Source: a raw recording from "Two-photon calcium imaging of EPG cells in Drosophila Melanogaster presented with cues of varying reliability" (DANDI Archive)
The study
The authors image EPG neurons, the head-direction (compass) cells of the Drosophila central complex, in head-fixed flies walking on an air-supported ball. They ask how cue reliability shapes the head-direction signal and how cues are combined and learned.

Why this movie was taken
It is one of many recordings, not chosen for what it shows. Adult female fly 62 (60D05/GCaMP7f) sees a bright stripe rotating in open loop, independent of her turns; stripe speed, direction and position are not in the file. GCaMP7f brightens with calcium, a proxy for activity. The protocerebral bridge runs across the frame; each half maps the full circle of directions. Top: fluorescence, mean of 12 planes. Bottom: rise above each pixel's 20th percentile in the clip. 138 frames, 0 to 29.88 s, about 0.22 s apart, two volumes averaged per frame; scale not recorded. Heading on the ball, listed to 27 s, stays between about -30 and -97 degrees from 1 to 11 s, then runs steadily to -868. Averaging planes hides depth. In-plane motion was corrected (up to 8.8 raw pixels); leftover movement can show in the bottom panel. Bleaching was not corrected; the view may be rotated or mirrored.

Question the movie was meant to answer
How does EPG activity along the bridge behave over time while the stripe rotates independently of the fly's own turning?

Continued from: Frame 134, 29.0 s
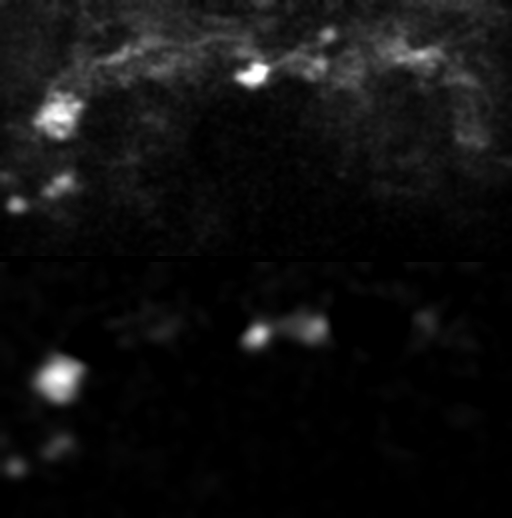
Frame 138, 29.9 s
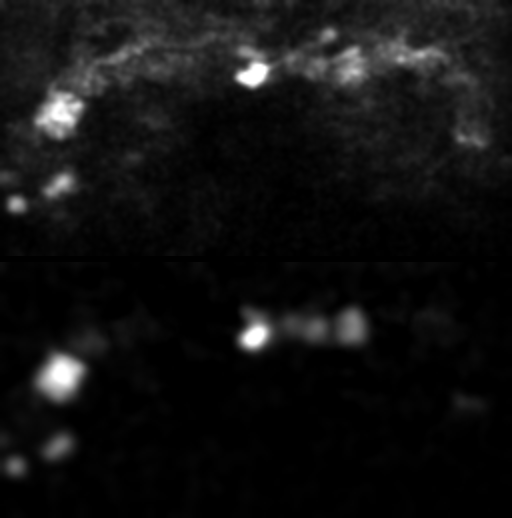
The EPG bump consolidates at its new direction, then starts forward by recruiting neighbouring cells. The last mid-arm remnants of the old bump fade. The outermost glomerulus of one half stays strong, while in the other half the second glomerulus from the midline rises faintly from 29.4 s and becomes that arm's peak by 29.9 s, as the first dims slightly. The outermost glomerulus's inner neighbour only begins to glow at 29.9 s. This stagger resembles 11 to 13 s, fitting the half-glomerulus offset between the two copies. Local excitation is probably pulling the leading cells in.

The midline spot brightens further while the bump barely shifts. It also lagged the outermost glomerulus near 11 and 22 s, so it probably shares that tuning but gains and loses calcium more slowly, as a cell body would.

Across the clip, the EPG network usually returned to one dominant direction, by neighbour steps, mergers or jumps. The sequence recurred about every 5.9 s, with alternate rounds most alike. Her turning has no such full-circle rhythm, so the rotating stripe probably paces the network, although its position is not recorded.

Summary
EPG neurons encode heading as a bump of activity on a ring, held together by local excitation and broad inhibition (known from other work). GCaMP7f shows two copies of it along the bridge, usually shifting together; read as interleaved ring wedges, the halves typically agree to about 10 degrees. The bump began at the outermost glomerulus of one half, with its partner just past the other half's midline. It crept forward, merged with a hill ahead (3.5–4.8 s), and was back near its start by 6.5 s after almost a full circle. It stepped backward to 9.2 s, jumped back toward the start (9.6–10.3 s), then advanced by neighbour steps, resisting a rival at 14.2 s. Two hills coexisted at 15.5 s and merged by 16.1 s. A contest from 16.8 s ended at intermediate directions by 18.3 s. Slow advances and backslips followed, with a distant hill rising at 22.2 s and rejected by 22.7 s, and a partial merger at 27.0 s. A rival won outright by 29.0 s, leaving a pattern at 29.9 s much like the first. These events recur with a period of about 5.9 s, alternate rounds matching best (11.8 s). Excitation probably recruits neighbours while inhibition decides between hills.

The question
Largely answered. EPG activity usually forms one direction in two matched copies and moves by neighbour steps, two-hill mergers and jumps, but in a regular rhythm: cells midway round peaked near 4.6, 10.3, 16.4, 22.2 and 27.7 s. The stripe is the likely pacemaker. In four other open-loop recordings, one from this fly, EPG activity recurs every 1.9 or 3.9 s, even while one fly turned only about 5 degrees in 8 s; a closed-loop recording shows no such rhythm. Self-motion matters less. The bump nearly circled the ring by 6.5 s although listed heading stayed within about 67 degrees from 1 s. It advanced roughly with her turning from 10.7 to 14.8 s (about 95 against 115 degrees), then gained only about 50 degrees net by 27 s while she turned about 675. Her turn rate also varies weakly near this period, so the stripe may steer her too. Reversals and jumps show that the network does not follow the stripe smoothly. Without stripe position, the stripe's exact speed and the tracking error cannot be measured; after 27 s heading is missing too.

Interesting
1. Rival hills had different fates: merger (16.1 s), rejection (22.7 s) or takeover (29.0 s). Their separation and relative strength may decide which. The fates are fairly certain, the rule is a guess. Test by optogenetically exciting EPG wedges at graded distances from the bump while imaging.

2. Strong and weak rounds alternated: the midway cells were bright near 4.6, 16.4 and 27.7 s, but weaker near 10.3 and 22.2 s. The stripe may circle every 5.9 s (about 61 degrees per second) with the network following fully only every other time, or every 11.8 s with a rival excited at the opposite direction. The alternation is clear over five rounds, its cause a guess. Align activity to recorded stripe position at several speeds, with her turning blocked.

3. The midline spot and presumed cell bodies brightened with the outermost glomerulus, but later: the spot was dim at 21.8 s and strong by 23.1 s while that glomerulus hardly changed. A delay of somewhat under a second accounts for most of the mismatch, so it may be the soma of a cell with that tuning, where calcium changes slowly. Shared tuning is likely; its identity is unknown. Inspect the unaveraged planes and trace it by photoactivation.

